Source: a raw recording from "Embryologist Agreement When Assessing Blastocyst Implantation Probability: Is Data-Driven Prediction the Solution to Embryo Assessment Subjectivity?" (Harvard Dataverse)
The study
Recordings of human IVF embryos, each in its own microwell, were graded for implantation probability by embryologists and by a model; three embryologists also gave morphology scores. There are no treatment or control groups. This embryo's grades and outcome are not given.

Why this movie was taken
It is one recording of many, made to follow an embryo in culture and later used for grading; it was not chosen for any particular event. It shows one living embryo in a round well of a time-lapse incubator (EmbryoScope-type, inferred). Grey is label-free transmitted light at one focal plane, with no fluorescent marker; the large ring is the well wall. 464 frames, about 15.0 min apart with slightly uneven spacing, run from 1.2 h to 117.0 h on the instrument's clock (zero inferred to be insemination). Frame 100 = 26.0 h, 200 = 51.0 h, 300 = 76.0 h, 400 = 101.0 h. Every source frame in this span is kept. No treatment is recorded; insemination method and culture conditions are unknown. Pixel size is not recorded. The movie comes from compressed video, shrunk to 360 px, with corner labels blanked, fixed contrast and no registration. Abrupt whole-field changes in position, focus or brightness are probably from the instrument or handling.

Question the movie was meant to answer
How do the form and internal organisation of this embryo change over the recording, and when does each visible change occur?

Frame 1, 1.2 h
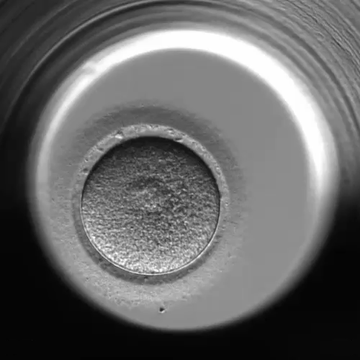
The system is a single human egg, just inseminated if the clock's zero is insemination, with the supplies to run its own first days. Its cytoplasm holds the mitochondria, maternal mRNA and proteins that drive early cleavage, and around it lies the zona pellucida, a glycoprotein shell that holds the later cells together. In human embryos generally, sperm entry sets off calcium oscillations that release the egg from meiotic arrest. It then extrudes a second polar body, forms two pronuclei, and divides without growing, so the cells get smaller. Major transcription from the embryo's own genome starts around the four- to eight-cell stage, followed by compaction and a fluid-filled blastocyst. The recording asks when this embryo reaches each visible step.

At 1.2 h it is still one undivided cell. The cytoplasm is evenly granular and fills the zona almost completely, leaving hardly any perivitelline space. No pronucleus is visible, as expected this early, and the faint central mottling is too vague to call a nucleus or spindle. I cannot identify a polar body, which may lie out of focus, so this frame alone does not prove fertilisation. The cumulus cells are already gone, which probably points to ICSI, where eggs are stripped before injection.

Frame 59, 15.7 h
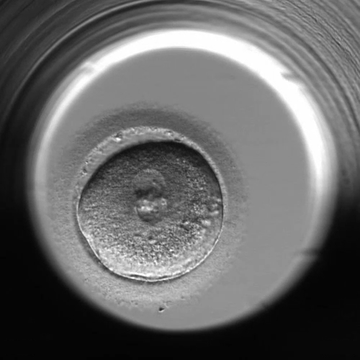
The egg has completed meiosis and become a zygote, with its two parental genomes probably now side by side in separate pronuclei. A small body bulges between egg and zona by about 3.2 h and is distinct by 6.0 h. Its timing fits the second polar body, which discards one maternal chromatid set. By 13.2 h a row of small vesicles occupies that area, perhaps polar body fragments. From about 3.2 h a pale, granule-poor patch also lies under a separate stretch of cortex and fades by 5.5 h. It could be a fertilisation cone over the sperm chromatin, but a local clearing of granules is possible.

One faint nuclear outline appears centrally by 7.0 h and a second beside it by about 8.5 h. One pronucleus is clear by 10.0 h, the other by 12.0 h, and the two abut by 13.2 h, enlarged and still intact at 15.7 h. In human zygotes, sperm-derived microtubules and dynein bring pronuclei together while DNA replicates; neither is visible here. A small bulge beside the lower pronucleus is probably overlap, but I cannot exclude a third nucleus.

Granules have also withdrawn from part of the cortex, leaving a smoother rim. In other human zygotes this halo is taken to mark microtubule-organised movement of cytoplasmic components toward the centre (PMC8620661), and mitochondria are probably among them here. The perivitelline space has widened on one side.

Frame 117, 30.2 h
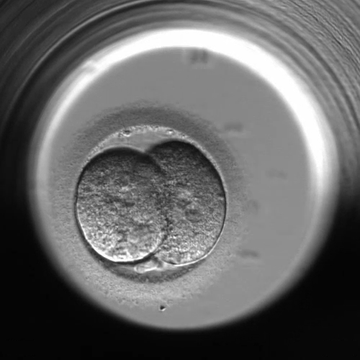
The zygote has gone through its first mitosis and is now a two-cell embryo. Both pronuclei stay intact and pressed together through 21.0 h, and only two full-sized ones are seen, so the bulge I flagged as a possible third nucleus was more likely pronuclear contents, perhaps nucleolar precursor bodies gathered at the shared interface. In human zygotes, chromatin clusters there before the envelopes break down.

The outlines fade at 21.2 h and are gone by 21.5 h, leaving a small elongated, granule-poor zone at the centre, probably the spindle region. Granules have spread back into the smooth cortex, consistent with microtubules reorganising for mitosis. About 2.5 h later, at 24.0 h, a furrow appears, presumably drawn in by an actomyosin ring. It is deep by 24.2 h, with ruffled surfaces on both sides. At 25.0–25.2 h bright blebs and a lobed bulge crowd the lower cleft, a sign of a turbulent cortex during cytokinesis. By 25.5 h two daughters are distinct, and by about 26.7 h they are smooth and rounded as cortical tension probably evens out.

The blastomeres look similar in size and overlap at 30.2 h. Small bodies in the cleft could be fragments left by that blebbing or polar body remnants. Neither daughter shows a clear nucleus, so I cannot judge nuclear number.

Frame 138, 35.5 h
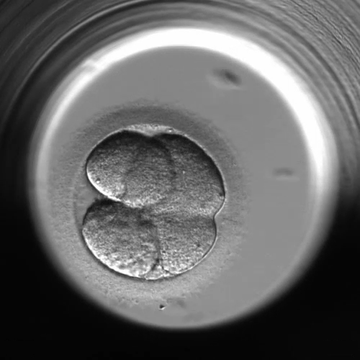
The embryo is going through its second round of mitosis, with both blastomeres dividing almost together. Until about 33.0 h each cell has patchy, coarse cytoplasm, probably organelle clusters typical of interphase. The right cell then becomes fine and even by 33.7 h, consistent with mitotic entry, when organelles disperse as microtubules rebuild into a spindle. The left cell clears only in part: its upper half becomes finer, but coarse patches persist lower down right up to division and pass to its lower daughter. Yet this cell divides first, so full loss of the patches is not needed for mitosis. No nucleus or spindle is resolved, so mitotic entry is inferred.

The left cell also lengthens along the contact face before dividing. It is uncut at 35.0 h and split across that axis by 35.2 h, as expected if the spindle lies along the long axis. Its sister shows no furrow at 35.2 h. At 35.5 h it has a shallow notch at its outer edge and a faint line crossing inward, so it is slightly behind, and I cannot confirm that its daughters are separated.

The embryo is therefore reaching four cells roughly 11 h after first cleavage. That short cycle fits cleavage without growth, run largely on maternal supplies.

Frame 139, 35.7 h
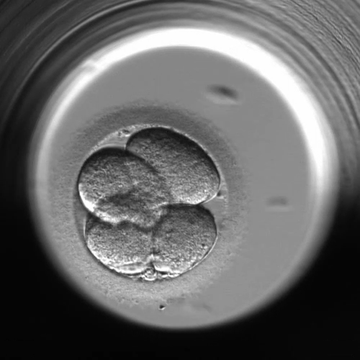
The second blastomere has now finished ingressing, bringing the embryo to four cells. The notch on its outer edge has become a cleft that runs in to the centre and opens onto the perivitelline space. Its sister was already cut at 35.2 h, so this cell trailed by only about half an hour. Such near-synchrony suggests that both daughters inherited similar cell-cycle machinery. Whether thin midbody bridges still join the new pairs cannot be seen.

The cells also shift quickly. One daughter of the first-dividing cell slides toward the centre and overlaps its neighbours, opening a gap beneath the zona where it had been. Cortical tension after cytokinesis and weak adhesion probably let the cells roll into a tighter packing confined by the zona, perhaps heading toward a tetrahedron, though one focal plane cannot establish this. That daughter's inner border is scalloped, as after first cleavage, so its cortex has probably not relaxed yet. Small rounded bodies, perhaps fragments or polar body remnants, are now clearer in the old cleft between the lower cells. No nuclei are resolved.

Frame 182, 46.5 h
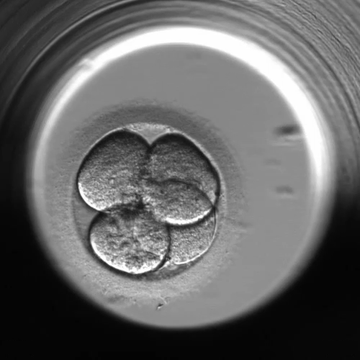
The embryo has settled into its third cell cycle: after rapid repacking, it holds four cells for nearly 11 hours. By 37.5 h the cells have found new positions and the scalloped border is smooth, consistent with cortical relaxation after cytokinesis. One upper cell then overlaps the cell below it in a lens-shaped area, which slowly enlarges. This is probably two blastomeres at different depths rather than a fifth cell, and supports the tetrahedral packing I suggested. Continued cortical tension and gradual contact growth could drive this slow shift, though compaction is not visible.

A faint round nucleus with small bright bodies, possibly nucleolar precursors, appears in the upper left blastomere at 41.2–44.7 h, supporting interphase. It is indistinct at 46.5 h, but focus could explain that. The lower left cell becomes progressively coarser as its organelles probably cluster, while the others stay finer. In human embryos, DNA replicates during this pause and embryonic transcription is rising; neither is visible here.

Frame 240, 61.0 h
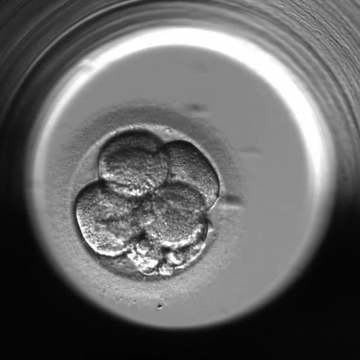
The embryo ends its long four-cell pause and goes through a third round of cleavage, shedding cytoplasm as it does so. At 51.2 h the upper left nucleus is visible again, so its earlier fading was probably focus. Between 52.0 and 52.2 h the upper right side changes abruptly: one cell pulls off the zona and an extra rounded outline lies beside it. This is probably the first of the four blastomeres dividing, though a cell rolling into view is possible.

From 52.7 h the lower left cell loses most of its coarse patches and rounds up by 53.5 h, suggesting mitosis. It elongates at 55.0 h, is cleft at 55.2 h and is two cells by 55.5 h. The upper left cell follows: its edge ruffles and blebs at 55.5–55.7 h, and overlapping outlines stand in its place by 56.5 h. The round is therefore spread over about four hours, less synchronous than the second.

Bright, irregular bodies first appear in the cleft of the dividing lower left cell at 55.2–55.7 h and are extensive by 58.5 h. These are probably cytoplasmic fragments, pinched off as the cortex blebs during division, though breakdown of the lower right cell is possible. Movement then slows and coarse texture returns to the lower left cell, consistent with interphase. At 61.0 h at least five large cells overlap; six to eight is probable, but hidden borders prevent a count. Distinct borders show no compaction.

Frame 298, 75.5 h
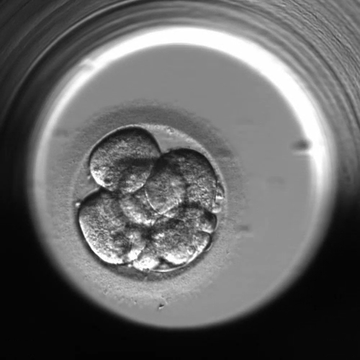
The embryo finishes an uneven round of cleavage, then spends most of the interval repacking rather than multiplying. The lower right cell is smooth through 62.5 h, then blebs at its outer edge from 62.7–63.0 h, is crossed by several clefts by 64.0 h, and is replaced by 65.7 h by a puckered central cell beside several small rounded bodies. This probably reflects a late mitosis with heavy cortical blebbing, making a blastomere plus anucleate fragments; partial breakdown of that cell remains possible. Coming about seven hours after its neighbours, it shows how far the cells have drifted out of step.

From 68.2 h change is slow. The puckered surface smooths, and by 70.7 h a larger rounded cell occupies the lower right, with fewer separate fragments. They may have been reabsorbed, as time-lapse has recorded in another human embryo (reviewed in PMC11092204), or simply hidden. The upper right cell slides inward, opening a gap beneath the zona.

The large outer cells show no clear division, and borders stay sharp, so adhesion has not flattened them into a compacted mass. Overlap still prevents an exact count; about eight cells is plausible.

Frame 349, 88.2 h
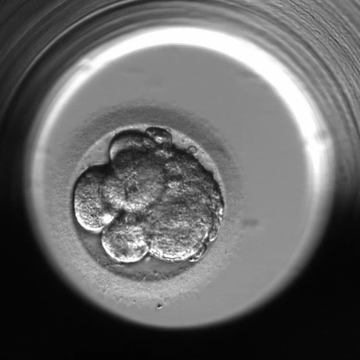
The embryo is beginning to compact, but unevenly, while its remaining large blastomeres still divide. Between 78.0 and 78.2 h the large upper right cell recoils and puckers, and by 79.7 h smaller, distinct outlines stand there, probably its daughters plus a neighbour shifting out of overlap.

From 84.0 h borders on the right blur, and by 86.2 h the right and lower cells form a nearly continuous mass. In human embryos, actomyosin contractility raises tension at the outer cortex and, with E-cadherin adhesion, spreads cell contacts; this probably does the same, without cell fusion.

The upper left cell stays outside this mass. It is smooth at 85.0 h, but by 85.2 h it is ruffled and has thrown off rounded bodies at both ends, and by 86.0 h it is several smaller outlines, probably a division with heavy blebbing. The lower left cell had joined the mass, but it rounds away from it at 87.2 h and is split by a sharp cleft at 87.5 h, so dividing loosens contacts that had already spread. At 88.0–88.2 h a rounded cell with radial texture overlies the centre. This resembles a mitotic array, but I cannot confirm mitosis. Small bodies remain outside the mass beneath the zona, so some material may be excluded from compaction.

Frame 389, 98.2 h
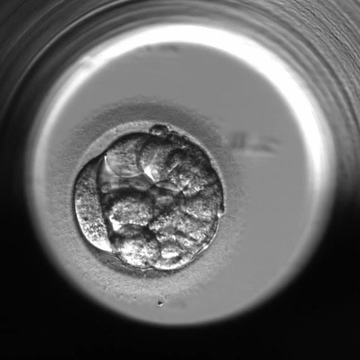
The embryo completes compaction and then begins to cavitate, moving from a morula toward a blastocyst. From 89.0 h a new border crosses the lower mass, and by 89.2–90.0 h smaller rounded cells replace it, consistent with more division. By 93.2 h the clefts have closed and most borders have blurred into a smooth-edged morula, so the earlier loosening was temporary. A few bodies, probably fragments, stay outside it. The large granular left cell joins the mass but keeps a distinct shoulder.

This state holds through 95.0 h. By 96.0–96.5 h sharp internal borders return while the outer contour stays smooth, which argues against simple decompaction. A narrow gap opens along the left cell by about 97.0 h and widens by 97.7 h. By 98.2 h it is a clear, granule-free space between that cell and the inner cells, and the cell has thinned to a crescent, probably becoming trophectoderm. In mammalian embryos, Na⁺/K⁺-ATPase drives ions inward, water follows, and tight junctions retain the fluid; the same probably opens this early blastocoel. A large vacuole remains possible until the space expands. No inner cell mass is yet identifiable.

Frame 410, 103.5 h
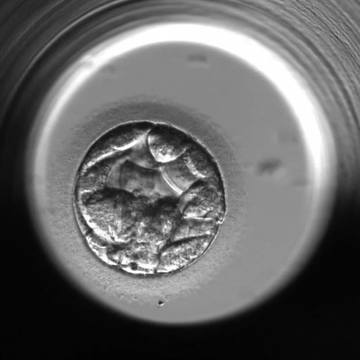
The embryo loses its first cavity, then refills and becomes a definite blastocyst. By 99.2 h the left cell, which I had called probable trophectoderm, thickens again and takes on a fine radial texture. By 100.0 h smaller lobes stand in its place, consistent with division. A curved clear pocket lies beside the upper left cells at 99.7–100.0 h, but by 100.7 h no cavity is visible and the outline is lobed. Mitotic rounding probably loosened an immature tight-junction seal and let fluid escape, though contraction or a focus shift could contribute.

As the left cell divides, a rounded body beneath it separates from the mass at 100.0–100.2 h. It stays outside, against the zona, until the growing embryo flattens it there by 103.5 h, so it is probably an excluded cell or large fragment.

Refilling is fast: a gap opens by 101.7 h, and by 103.5 h a broad cavity is bounded above by a thin, stretched cell. Renewed ion-driven water entry, held by better-sealed junctions, would explain this. The embryo now presses against the zona almost all round, closing the perivitelline space. The thick cell group below the cavity may include the future inner cell mass, but it is not yet a distinct cluster.

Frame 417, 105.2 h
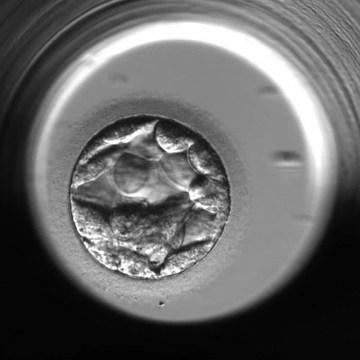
The blastocyst is now expanding steadily, with no collapse between 103.5 and 105.2 h. Its outer diameter grows by roughly 6%, or nearly a fifth in volume if it is about spherical, too fast for growth alone. This probably reflects net fluid uptake, and it supports the idea that the junctional seal has matured since the first cavity was lost. Because the embryo already filled its shell, it must now be stretching the zona.

The cavity spreads sideways along cell contacts. By 104.0 h it has parted the upper left cell from the lower group, opening a wedge to the outer wall. By 104.7 h the right-hand cells bulge into it separately, and a clear pocket below them widens, crossed by a thin strand that may be a stretched cell contact. Pressure probably opens these weaker contacts.

The lower cells flatten into a broad bank, still not a distinct inner cell mass. A rounded outline within the cavity is probably a wall cell above or below focus, though a vacuole is possible.

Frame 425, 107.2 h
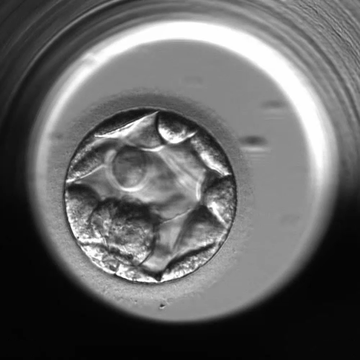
The blastocyst keeps inflating without a collapse, and the cavity is now carving a discrete inner cluster out of the lower cell bank. The embryo's diameter grows by another 7% or so, roughly a fifth or more in volume if spherical, so fluid pumping still outpaces any leak and the zona stretches further.

From 106.0 h the central lower cells draw into a rounded mass with a sharp right edge. By 107.2 h a widening clear gap separates that mass from the right wall. This is now the best candidate for the inner cell mass, probably held together by cell adhesion as fluid opens weaker contacts, although identity cannot be read without markers. A taut strand still joins it to the right wall from 106.2 h, either a stretched cell process or a wall-cell border.

The right-hand cells bulge less and spread along the zona by 107.0 h, consistent with trophectoderm stretching under pressure. The round body within the cavity hardly enlarges, so it does not share the cavity's expansion; a cell or isolated vacuole remains possible.

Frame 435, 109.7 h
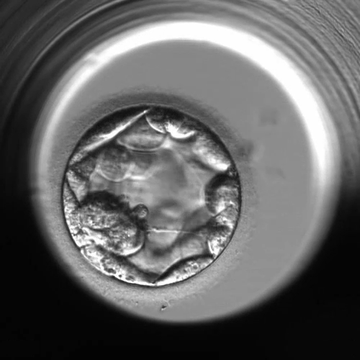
The blastocyst first keeps expanding, then stalls, while its wall cells divide and add the cells needed to cover a larger surface. At the top, a domed wall cell at 107.7 h has become two lobes by 108.0 h, consistent with cytokinesis. The large lower right cell gives way to smaller rounded lobes by 108.2–108.5 h, which spread along the wall by 109.7 h. No collapse follows, unlike around 100 h, so junctions seem to hold fluid better through mitotic rounding than they did then.

Diameter rises by about 5% up to 108.5 h, as fast as before, then levels off near 109.0 h and slips back by about 1.5% at 109.7 h. Fluid loss has probably caught up with pumping, through leakier junctions or higher pressure against a stretched zona and wall; the movie cannot separate these.

The round body in the cavity stays single through 109.2 h, then appears as two smaller outlines from 109.5 h. This favours a dividing cell, probably in the wall, over a vacuole.

The candidate inner cell mass tightens against the left wall as fluid undercuts its lower side. A small vesicle, perhaps a bleb or excluded fragment, persists on its edge from 109.0 h. The strand to the right wall lengthens without breaking. It resembles the cytoplasmic strings that join inner cell mass to mural trophectoderm in other human blastocysts (PMC10366360).

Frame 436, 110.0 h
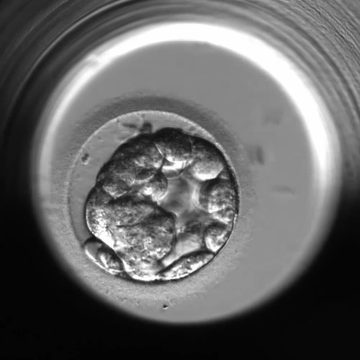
The blastocyst abruptly collapses, losing in about 15 minutes all the net expansion it had gained since 103.5 h. Its diameter falls by about 16–18%, some 40–45% of its volume if roughly spherical, and the cavity shrinks to a small pocket. Pumping cannot reverse that fast, so fluid probably escaped through a breach in trophectoderm junctions, pushed by cavity pressure and wall tension. The trigger is not visible. Several wall cells had divided in the preceding two hours and expansion had already stalled, so a junction weakened around a dividing cell is one possibility.

The stretched upper left wall springs back into thick, rounded cells, showing elastic or actomyosin recoil. It leaves the zona there but stays against it on the right. The zona shrinks only about 5%, reopening the perivitelline space and exposing small debris. A lobed body at the lower left stays outside, in the place where a rounded body was shut out of the mass near 100 h, so it is probably the same excluded cell or fragment. The candidate inner cell mass looks broader but now merges with neighbouring cells, and the strand is no longer visible.

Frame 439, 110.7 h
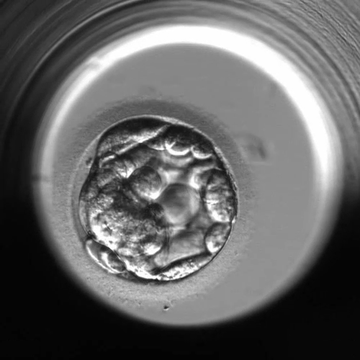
The blastocyst starts refilling at once, so the breach has at least partly closed and the trophectoderm can again gain fluid faster than it loses it. Its outline grows by about 5–6% in mean diameter between 110.0 and 110.7 h, still well short of its size before collapse. Nearly half of this comes in the first 15 minutes, when the upper left wall swings out toward the zona. Renewed ion-driven water entry would explain the widening cavity, but cells relaxing after recoil and sliding outward probably contribute, because the new bulge is mostly thick, granular cytoplasm rather than thin wall.

The zona meanwhile shrinks by nearly 4% more, so its slower elastic recoil also helps close the perivitelline space.

By 110.5 h a long straight border marks off the upper left bulge from the cells beneath, suggesting tension along a contact. Below it a rounded cell protrudes into the cavity. A smooth round outline beside it is probably an out-of-focus wall cell or a fluid pocket. The candidate inner cell mass stays bulky, its edge now less distinct.

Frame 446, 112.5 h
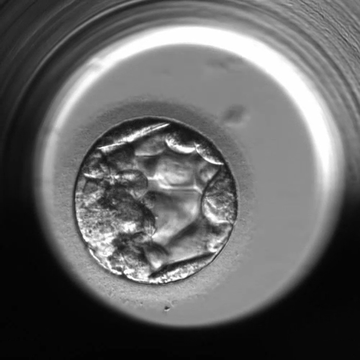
The blastocyst leaks a second time, then refills until it occupies the zona once more. Little changes by 111.0 h, but at 111.2 h the upper and left walls have pulled inward, reopening the perivitelline space, and the inner cells crowd the cavity. Diameter drops by about 7%, roughly a fifth of the volume if spherical. This is a smaller loss than at 110.0 h, but it leaves the embryo about as small as the first collapse did. Any resealing by 110.7 h was therefore incomplete, and a junction was probably still weak.

Refilling is then quick. The embryo is only part-way back at 111.7 h, but the gap has closed by 112.2 h, a gain of about 13% in diameter within an hour. That is about three times the earlier pace of expansion, so wall cells spreading back out probably add to ion-driven fluid uptake. The zona also comes to meet the embryo: it has recoiled to about a tenth below its diameter before the first collapse, so the embryo fills a smaller shell and has not restretched it.

As the cavity refills, the smooth round outline becomes angular, bounded by a taut straight line from 111.7 h. That favours stretched wall cells out of focus, pulled along their contacts, over a separate fluid pocket. The lobed body outside is squeezed flat against the zona and becomes hard to distinguish. Nearby cells separate into distinct outlines, through division or rearrangement. The candidate inner cell mass stays broad and irregular on the left.

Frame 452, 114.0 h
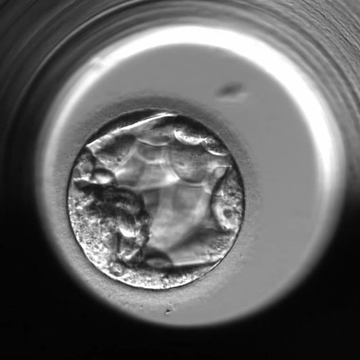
The blastocyst now holds its fluid and expands without another leak, restretching the zona as it goes. Its diameter grows by about 9% in 1.5 h, nearly 30% in volume if spherical, and regains its size before the collapses. The junctions weakened then have probably resealed while ion-driven water uptake continues. In diameter this is about half again as fast as the expansion before 108.5 h, perhaps because the once-stretched zona and wall now yield more easily.

Rising pressure spreads the trophectoderm. The upper left cells thin and draw apart, and a network of polygonal outlines becomes clear across the cavity. This strengthens the reading that the earlier smooth outline was out-of-focus wall cells, meeting at taut contacts. At the bottom, a rounded cell bulging into the cavity flattens to a lens by 114.0 h. A right-hand wall cell shows a small round body from 113.7 h, possibly a nucleus or a vacuole.

Fluid also undercuts the upper side of the candidate inner cell mass, which separates from the upper left wall and gains a sharper border from 113.2 h. It remains broad and lobed, with a small bleb or fragment on its edge through 113.7 h, so tight compaction is not yet evident.

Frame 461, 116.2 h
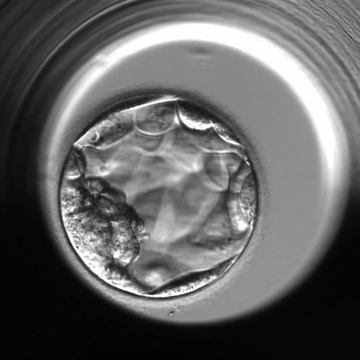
The blastocyst inflates without a visible leak for another 2.2 h, and its inner cells gather into a more cohesive cluster. Its diameter grows by about 12%, roughly 40% in volume if spherical, supporting a resealed trophectoderm in which ion-driven water uptake exceeds leakage. The zona stretches with it.

The trophectoderm spreads under this pressure. The bulging right-hand cell flattens from 114.7 h, and its round body is lost from view, while the lower wall thins between pointed contacts. At the upper right, one large rounded outline at 114.0 h is followed by two by 114.7 h. This could be division, but reshaping or focus could also explain it.

The candidate inner cell mass stays on the left wall as fluid clears its lower edge. Individual cells become distinct within it by 115.2 h. A rounded cell domes from its top through 115.7 h, then flattens into the cluster by 116.2 h, probably as adhesion increases contact. This strengthens the inner cell mass reading, though lineage remains unmarked. No breach of the zona or hatching is visible.

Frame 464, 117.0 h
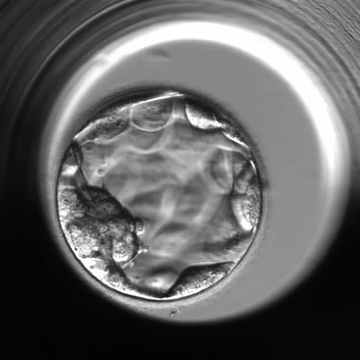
The embryo ends the recording as an expanding blastocyst, still enclosed by its zona and with no visible breach or new leak. Its diameter grows only about 3% in 45 minutes, roughly 10% in volume if spherical, so fluid uptake still exceeds leakage.

Expansion stretches the trophectoderm unevenly. At the top, a narrow contact between two wall cells opens into a clear gap by 117.0 h, probably bridged by thin cytoplasm since the cavity holds. The lower right wall cell instead thickens progressively from 116.5 h into a wedge bulging inward. This could be early mitotic rounding or local contraction, but no division is seen.

The candidate inner cell mass draws away from the upper left wall, with strands lengthening between them, probably cell processes still adhering. Its cavity-facing edge smooths at 116.5 h, becomes lobed at 116.7 h and smooths again by 117.0 h, so its cells are still rearranging and my earlier reading of steadily increasing cohesion was too simple. Small blebs or fragments persist on that edge.

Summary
Maternal stores and a confining zona let a human egg divide without growing, until its cells adhere, seal and pump fluid. Pronuclei became clear at 10.0–12.0 h and had gone by 21.5 h. Cleavage began at 24.0 h, giving two distinct cells by 25.5 h and four by 35.7 h. After a long third cycle, division resumed at about 52–56 h, with a late division near 63–64 h, blebbing and probable fragmentation, giving about eight cells.

Compaction began at 84–86 h, partly reversed during probable divisions at 87–90 h, and produced a smooth morula by 93.2 h. A first cavity, opening from about 97.0 h and clear at 98.2 h, was lost by 100.7 h, and a broad one was established by 103.5 h. Probable ion-driven water uptake then expanded the blastocyst, stretching trophectoderm and zona and carving out a candidate inner cell mass. Expansion stalled near 109.0 h, and collapses at 110.0 h and 111.2 h showed that the junctional seal could fail, but the embryo refilled the zona by 112.2–112.5 h. By 117.0 h diameter was roughly a third greater than at 103.5 h, with no visible hatching.

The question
The movie answers this partly: clearly for overall form, less well for internal organisation. One cell (1.2 h), four cells (46.5 h), an established cavity (103.5 h), collapse (110.0 h) and an expanded blastocyst with a left-sided inner cluster (117.0 h) are plain. Pronuclear loss, the first two cleavages and the collapses are timed to within about 15–30 minutes.

Overlap in one focal plane hides exact cell counts after four cells and the synchrony of later divisions. Compaction and first cavitation are gradual or reversible, so each has a window rather than one time. Inner cell mass identity, molecular causes and implantation potential cannot be read here.

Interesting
1. Cavity loss may follow wall-cell division. Lobes suggesting division accompanied the first loss near 100 h. Wall divisions from 108.0 h were followed by a stall near 109.0 h, a slight shrinkage at 109.7 h and the 110.0 h collapse. Mitotic rounding may weaken immature junctions, although pressure against the zona could also cause the stall. Confidence is low to moderate. Imaging chromatin and ZO-1 in donated embryos, with a dextran leak assay, would test whether breaches occur beside mitotic cells.

2. Cytoplasmic texture may report cell-cycle state, but loosely. Coarse patches vanished from the right blastomere before second cleavage, and the lower left blastomere repeated this around the third. The left two-cell blastomere, however, kept some patches and still divided first. Organelles probably cluster in interphase and disperse, often incompletely, for mitosis. Confidence is low to moderate for timing, low for identity. Live mitochondrial, ER and DNA dyes, plus brief microtubule disruption, would test this.

3. The zona recoils slowly. Expansion had stretched it by about a fifth. At 110.0 h the embryo lost 16–18% of its diameter but the zona only about 5%; over the next two hours it recoiled to about 10% below its diameter before the collapse, keeping roughly a third of its stretch. This suggests viscoelastic behaviour, which other work reports for the oocyte zona (PMC7979617), and the embryo then re-expanded faster than before. Confidence is moderate; partial wall contact may have held the zona open, and the link to faster re-expansion is a guess. Stretch-and-release measurements on isolated zonae would test it.

